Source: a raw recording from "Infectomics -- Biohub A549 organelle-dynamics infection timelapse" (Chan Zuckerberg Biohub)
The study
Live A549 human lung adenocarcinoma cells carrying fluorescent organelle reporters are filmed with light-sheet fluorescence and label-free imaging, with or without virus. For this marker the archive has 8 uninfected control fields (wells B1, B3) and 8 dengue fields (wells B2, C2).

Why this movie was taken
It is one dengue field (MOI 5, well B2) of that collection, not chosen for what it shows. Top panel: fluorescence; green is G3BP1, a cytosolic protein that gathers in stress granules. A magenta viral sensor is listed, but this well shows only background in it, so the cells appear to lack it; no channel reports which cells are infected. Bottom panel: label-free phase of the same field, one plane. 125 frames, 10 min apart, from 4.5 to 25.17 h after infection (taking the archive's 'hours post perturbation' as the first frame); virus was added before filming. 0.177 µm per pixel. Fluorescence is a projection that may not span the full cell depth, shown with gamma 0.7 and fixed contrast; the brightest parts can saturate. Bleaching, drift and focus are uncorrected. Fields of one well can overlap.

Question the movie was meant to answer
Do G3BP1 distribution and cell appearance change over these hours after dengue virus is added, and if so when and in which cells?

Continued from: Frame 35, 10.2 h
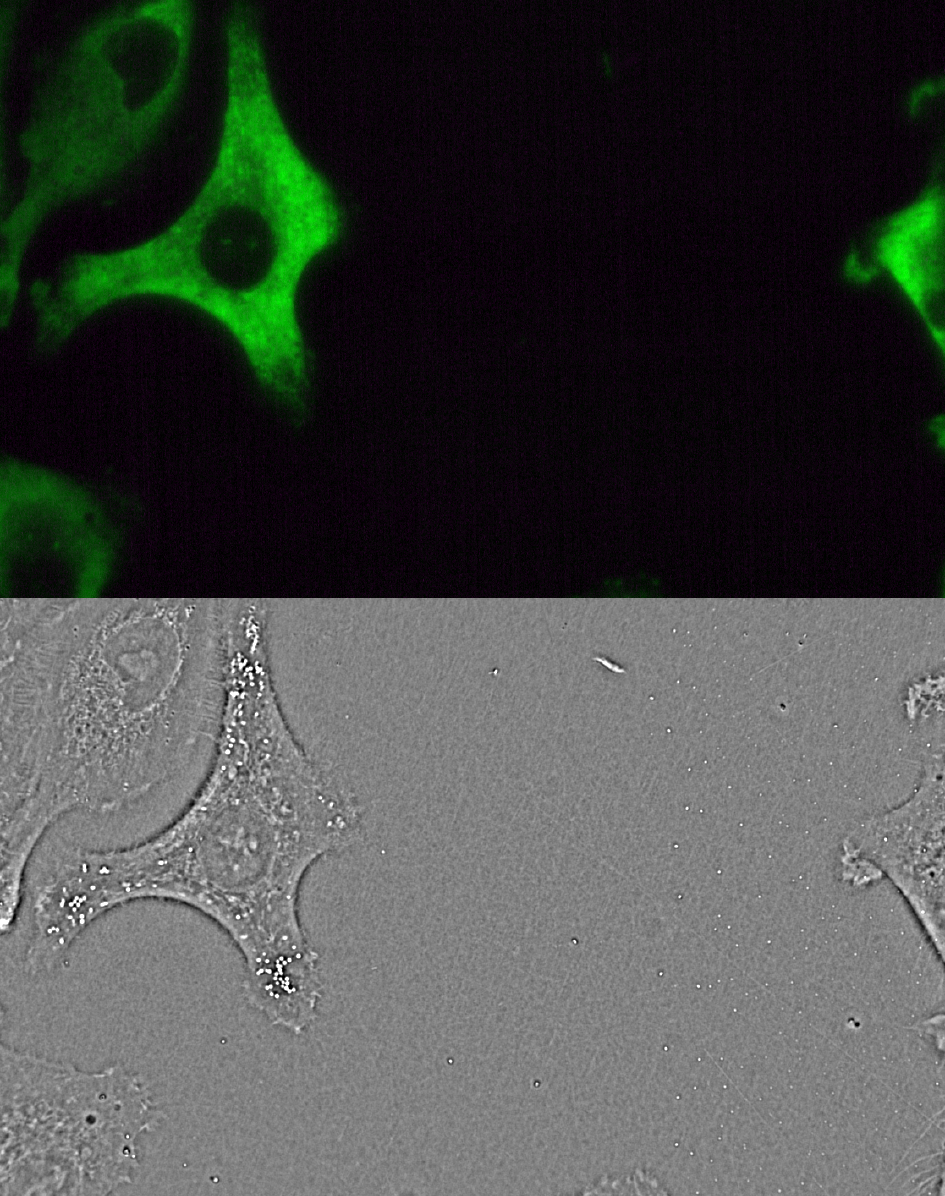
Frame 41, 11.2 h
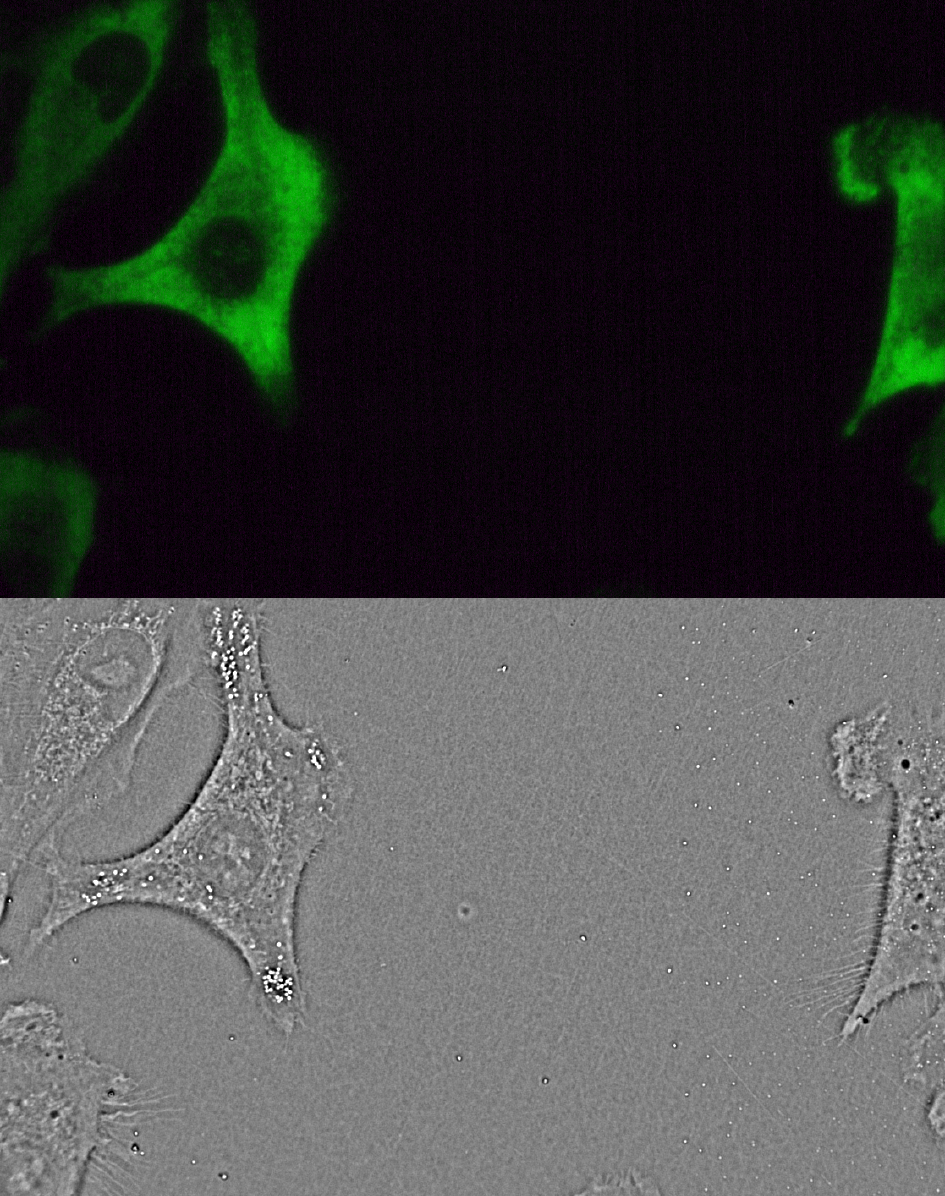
The far-side cell reverses its polarity. The ruffle it raised at 10.2 h grows into a sheet with a G3BP1-bright rim by 10.3 h. The sheet folds back, re-forms as a ~16 µm crescent at 10.7 h, shrinks to a knob on a thin neck by 10.8 h, then is gone. That end becomes a taper trailing retraction fibres, while a new crescent ruffle opens at the opposite corner by 11.2 h. Probably Rac-driven actin assembly shifted between corners as contraction dominated at the old one. The bright rims match folded edges in phase, so they are not stress granules.

The lower-left cell similarly pushes out a lobe by 10.7 h, then withdraws it, leaving fibres on the substrate.

The central cell's nucleus moves back about 3 µm from the open side, undoing its earlier advance, while its free corner ruffles, broadens and receives vesicles. Its G3BP1 stays diffuse; the blurrier nuclear outline probably reflects focus. Nothing yet separates infected from uninfected cells.

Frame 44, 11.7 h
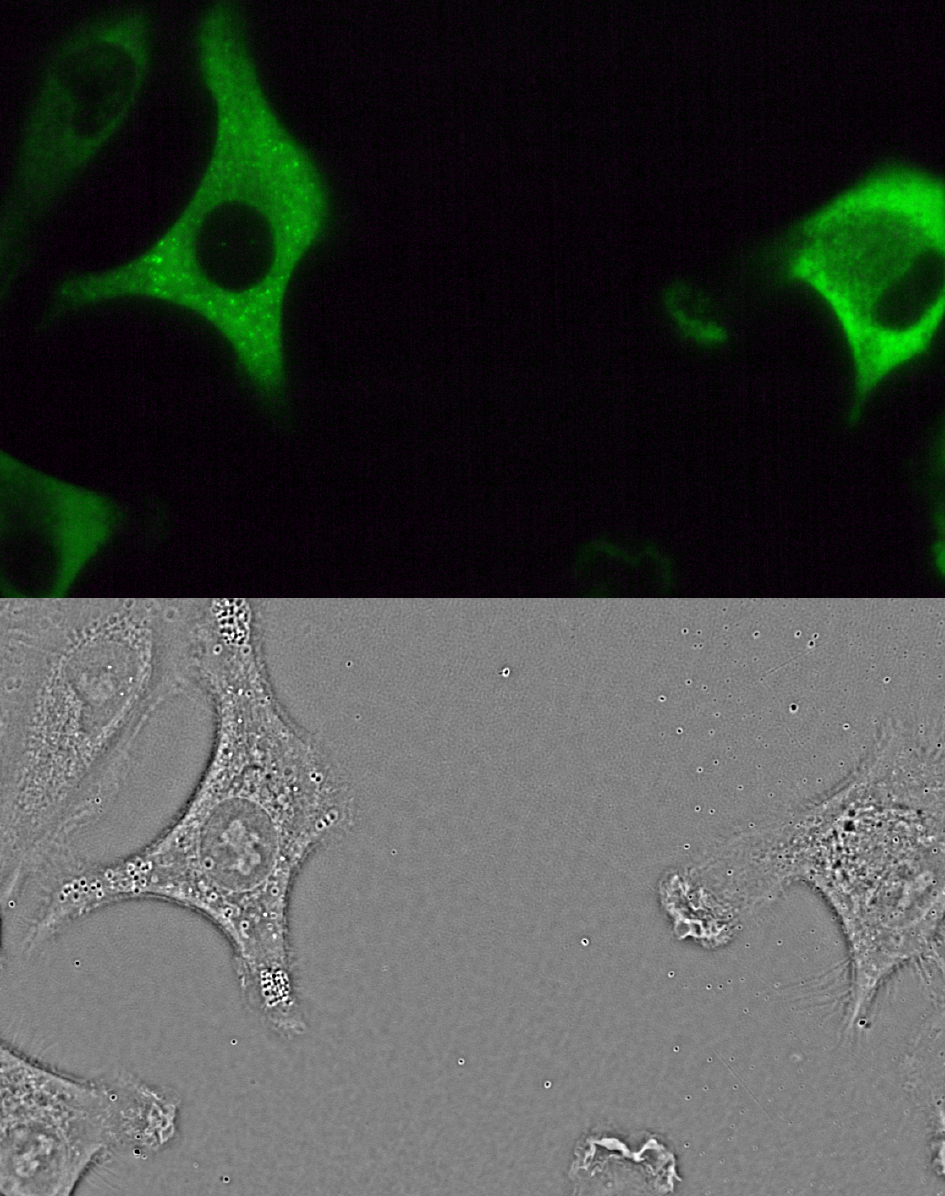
The central cell may be starting to condense G3BP1. At 11.7 h, many small bright foci dot its cytoplasm and arms, absent ten minutes earlier, while the nucleus stays dark. Scattered submicron puncta are what early stress granules would look like if translation initiation had just stalled, perhaps through PKR and eIF2α. Focus shifted too, sharpening the nuclear outline, so a deeper plane may be revealing existing foci; a similar phase shift at 11.3 h showed none, which weakens that reading. Whether they persist will decide, and infection remains unmarked. The cell stays spread.

The far-side cell shows no comparable scattered puncta and commits to its new front. The crescent ruffle travels about 40 µm, roughly 1.3 µm/min, drawing out a thin G3BP1-poor sheet. Thick cytoplasm and the nucleus follow into view, while the lower corner remains tethered. The lower-left cell withdraws a lobe by 11.5 h and extends another by 11.7 h, and a new ruffled edge enters the bare area from below.

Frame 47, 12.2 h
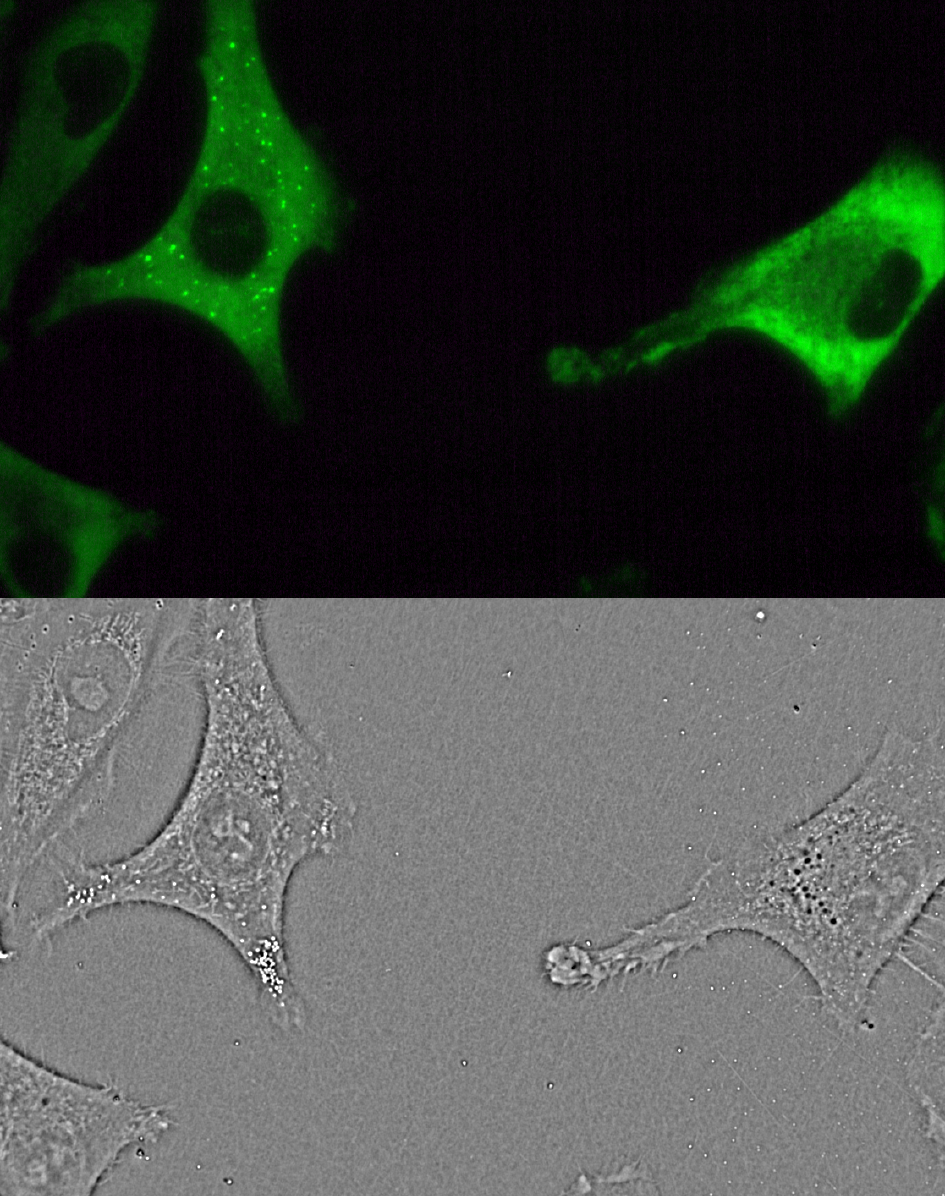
The central cell has a sustained G3BP1 condensation response, probably genuine stress granules. Its foci persist for 30 min and become fewer, larger and brighter, as expected when small mRNA-protein condensates fuse or grow at others' expense. They stay visible although phase focus changes by 12.0 h, so the focus explanation I raised at 11.7 h now looks weak. Few lie among the vesicles packed into its lower extension, which argues against vesicle signal. Stalled translation initiation is the likely cause; by about 12 h, dengue RNA activating PKR is plausible, but other stresses are not excluded. The other cells in view stay diffuse, so the response is cell-specific. The responder remains spread and still ruffles its free corner.

The far-side cell's front advances another ~22 µm by 12.0 h, then nearly stalls. Its sheet collapses into a narrow neck ending in a knob, while its nucleus follows ~3 µm and the lower corner's tether shortens. Streaks along the neck match folds in phase, not granules.

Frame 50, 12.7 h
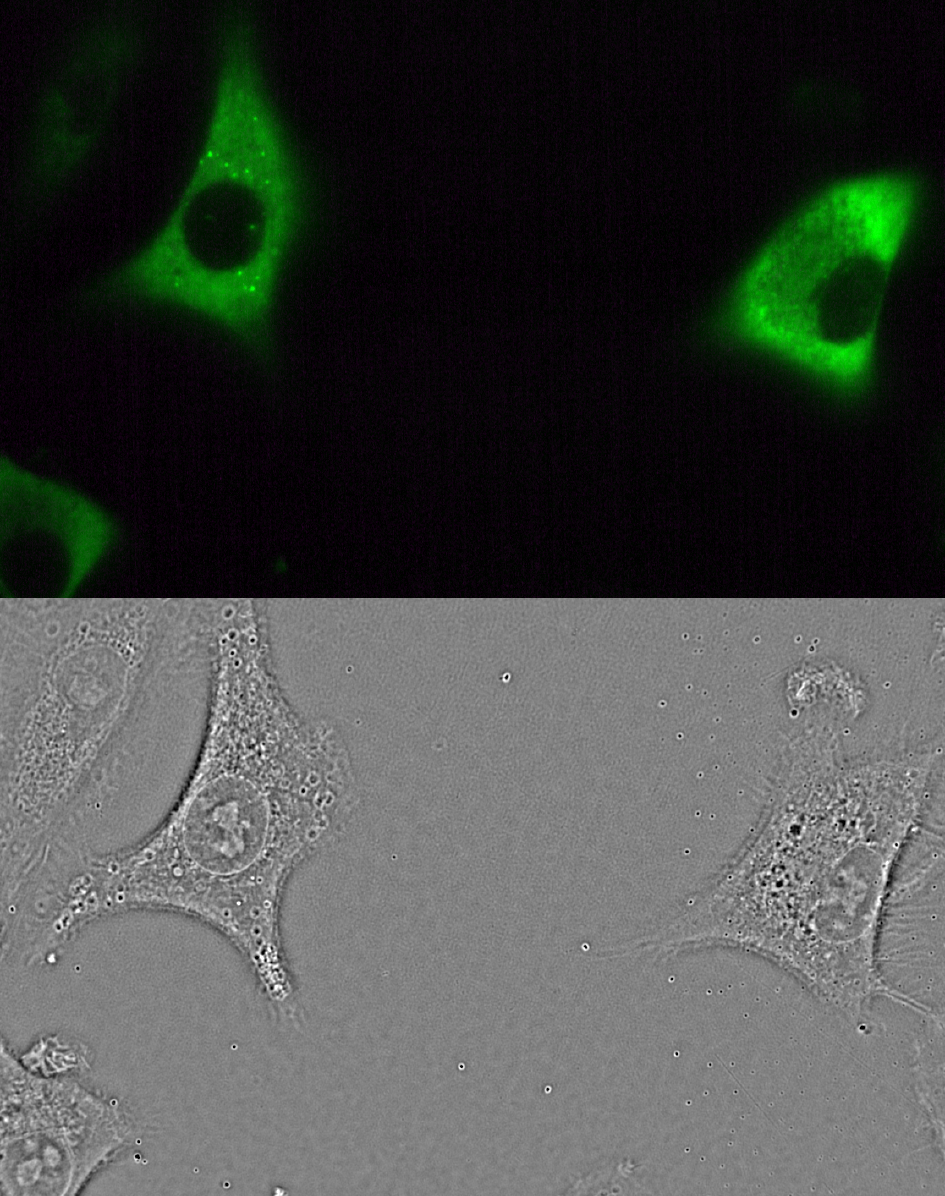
The far-side cell switches fronts again. The knob on its old neck crumples by 12.3 h and collapses into a thin taper, while a ruffle appears on its flank. That ruffle opens into a crescent and travels about 28 µm by 12.7 h, roughly 1.4 µm/min, ending on a narrower stalk. The rear edge withdraws toward the open area, leaving a fringe of probable retraction fibres, and the nucleus advances about 5 µm. Actin assembly has probably moved to the flank while actomyosin contraction clears the old front and rear.

The central cell still holds G3BP1 foci an hour after they appeared, supporting sustained stress granules. Fewer are visible, but the fluorescence plane has shifted: its arms fade while phase shows them intact, so disassembly cannot be inferred. No comparable puncta are clear elsewhere, although the far-side cell's cytoplasm is mottled. The upper-left neighbour is smooth while sharp at 12.3 h, then too defocused to judge. The lower-left cell raises a new crumpled ruffle.

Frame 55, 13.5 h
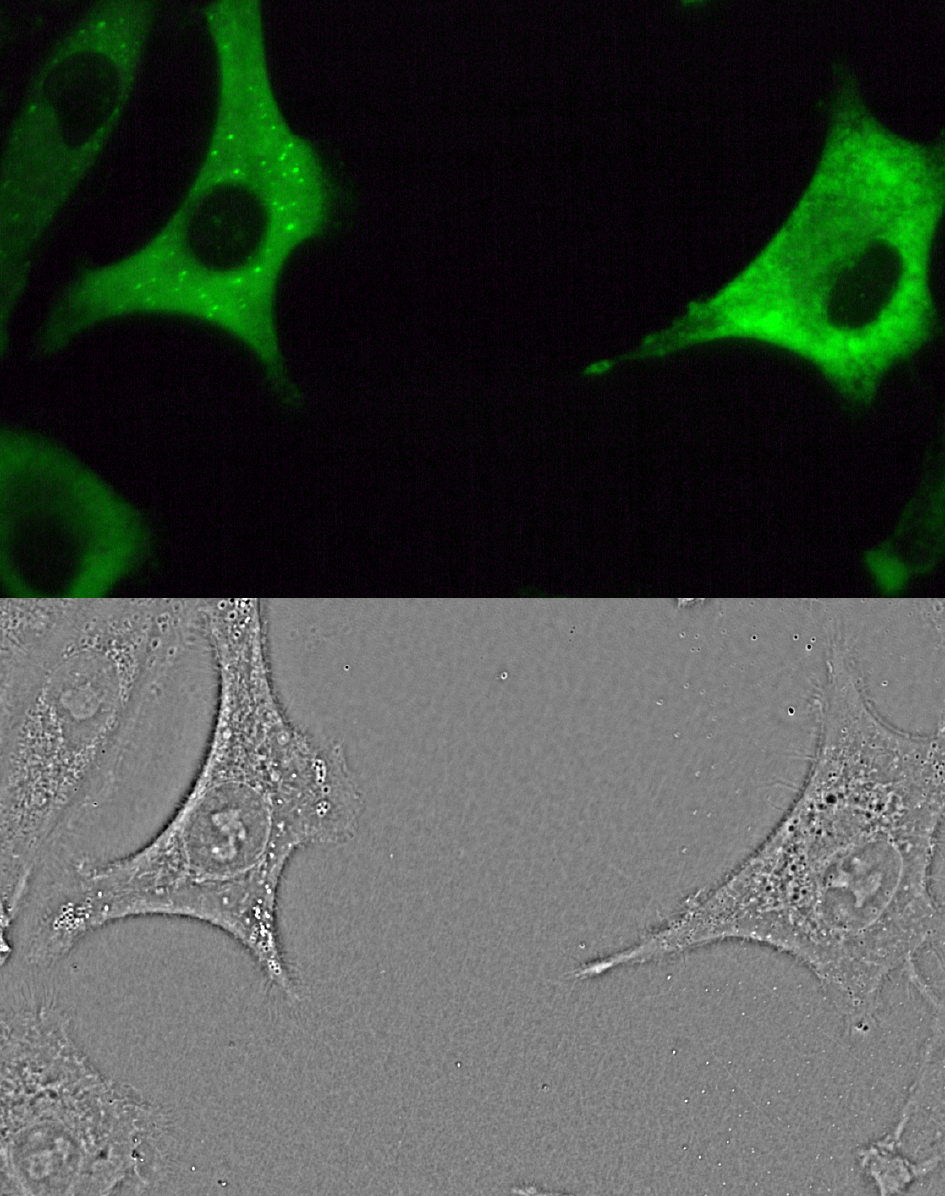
The central cell keeps its stress-granule-like foci, now almost two hours after they first appeared, so this is a sustained condensation response. They are visible in every frame, and at 13.5 h, when the fluorescence plane returns to the spread arms, many bright ones reappear; the apparent loss at 12.7 h was therefore probably focus, not disassembly. The cell remains spread and its free corner still ruffles. The upper-left neighbour joins the response: smooth when sharp at 12.3 h, it shows puncta from about 12.8–13.0 h, and at 13.5 h, sharp again, bright ones lie around its nucleus and through its cytoplasm. Its onset therefore trails the central cell's by roughly an hour. The far-side cell, equally sharp, is only finely mottled.

That cell keeps switching direction. Its front advances another ~9 µm by 12.8 h, then collapses to a taper by 13.0 h. Meanwhile a knob-tipped arm extends ~14 µm along its old retraction fibre, holds position and thickens, and its rear edge re-spreads across the fibre fringe. Residual adhesions probably guide this reuse. Infection remains unmarked.

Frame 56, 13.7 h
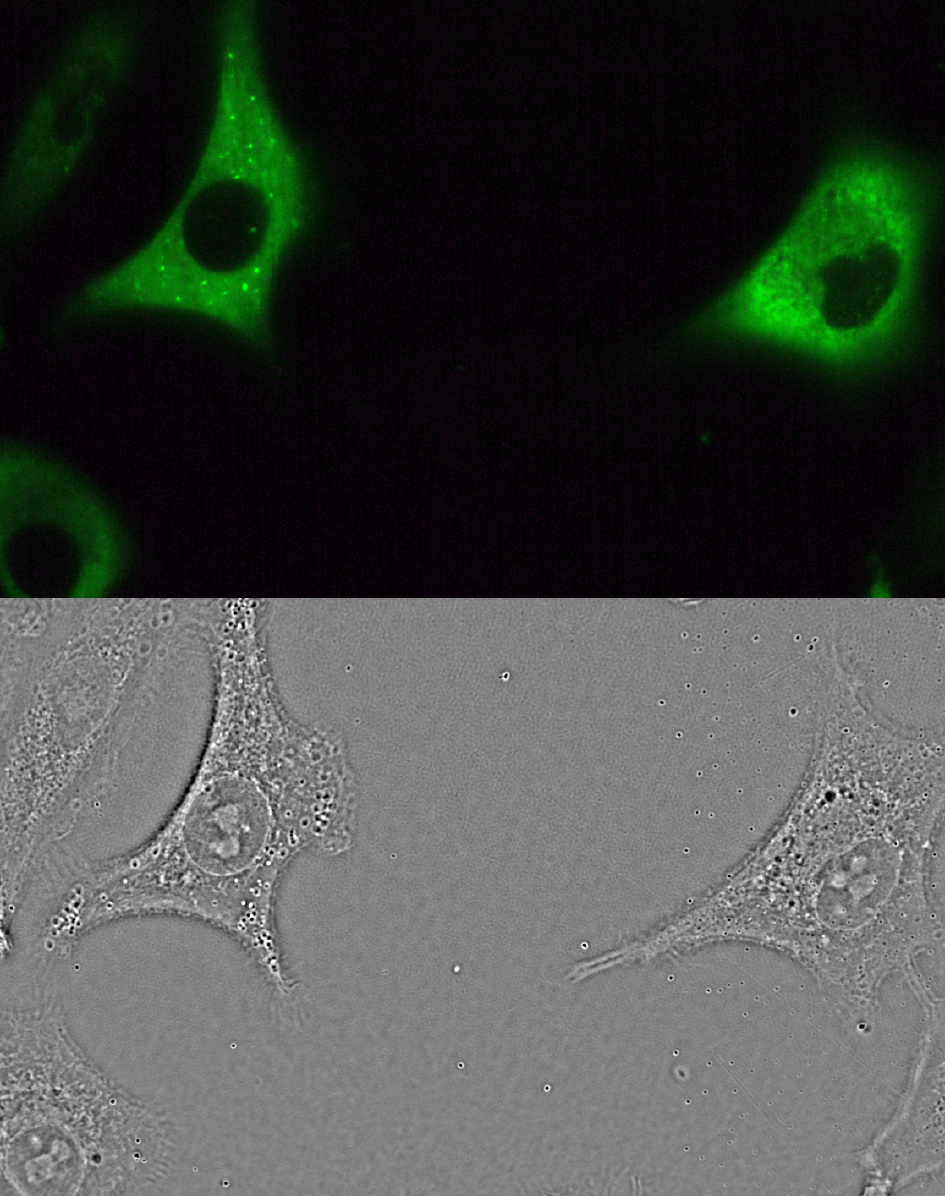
The central cell keeps its G3BP1 foci through a change in imaging depth, which adds support for true stress granules spread through its cytoplasm. Most of this frame's apparent change is that depth shift: arms and edges vanish from the fluorescence while phase shows all the cells still spread, so nothing has retracted or rounded up. In the probably higher plane, bright puncta still dot the cytoplasm around the nucleus and up the arm, as expected of condensates dispersed in three dimensions. Fewer are visible than at 13.5 h, but that cannot be read as disassembly.

The far-side cell, cut through its thicker body, shows fine reticular mottling without comparable bright foci, probably cytoplasm threaded between organelles that exclude G3BP1. Its nucleus looks larger and indented, likely a different section, since phase shows an oval. Its arm holds position while the knobbed tip flattens into two parallel strands. The upper-left neighbour is dim at this depth but still holds a few puncta over and beside its nucleus, so its response also continues.

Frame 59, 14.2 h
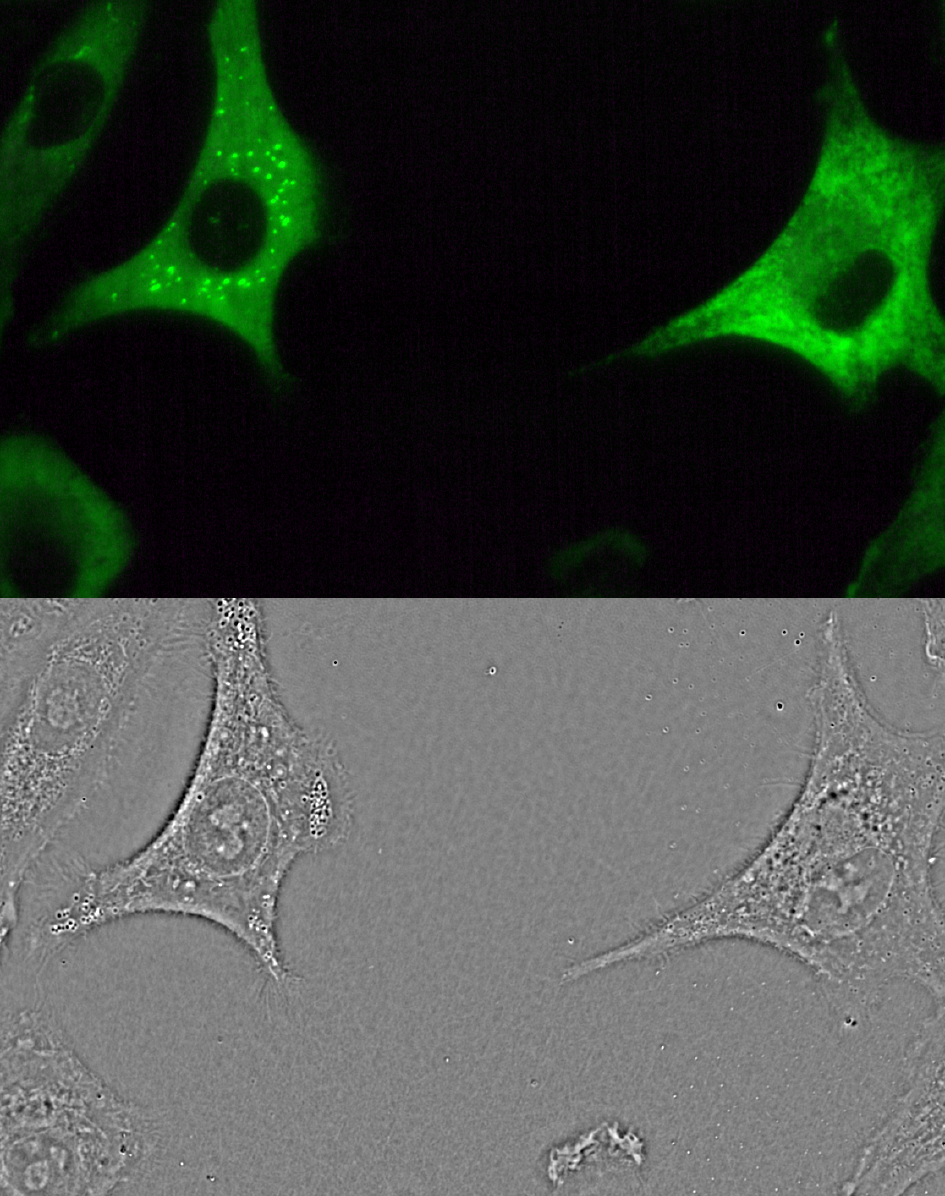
The central cell sustains its G3BP1 condensates about two and a half hours after they appeared, and they now form a prominent perinuclear population. At 14.2 h large, bright foci crowd the cytoplasm around the nucleus, with smaller ones along the arms. Some may have grown by fusion, but the imaging plane has moved back toward the spread cell base, so the jump from 14.0 h cannot be read as new assembly. The vesicles in its free corner meanwhile gather from a scatter into a tight row, probably by microtubule transport. The foci lie mostly between this row and the nucleus, further evidence that they are not vesicle signal.

The upper-left neighbour's response is already weakening: clear puncta at 13.8 h dwindle to a few beside its nucleus and along its edge at 14.2 h, although its base is in sharp focus. The far-side cell, now sharply resolved, remains mottled without comparable foci, strengthening the cell-to-cell difference. Its arm stays anchored as the paired strands at its tip merge into one taper. Another cell pushes a crumpled, G3BP1-poor ruffle about 17 µm wide into the bare area from below, and the lower-right cell's edge broadens. Infection remains unmarked.

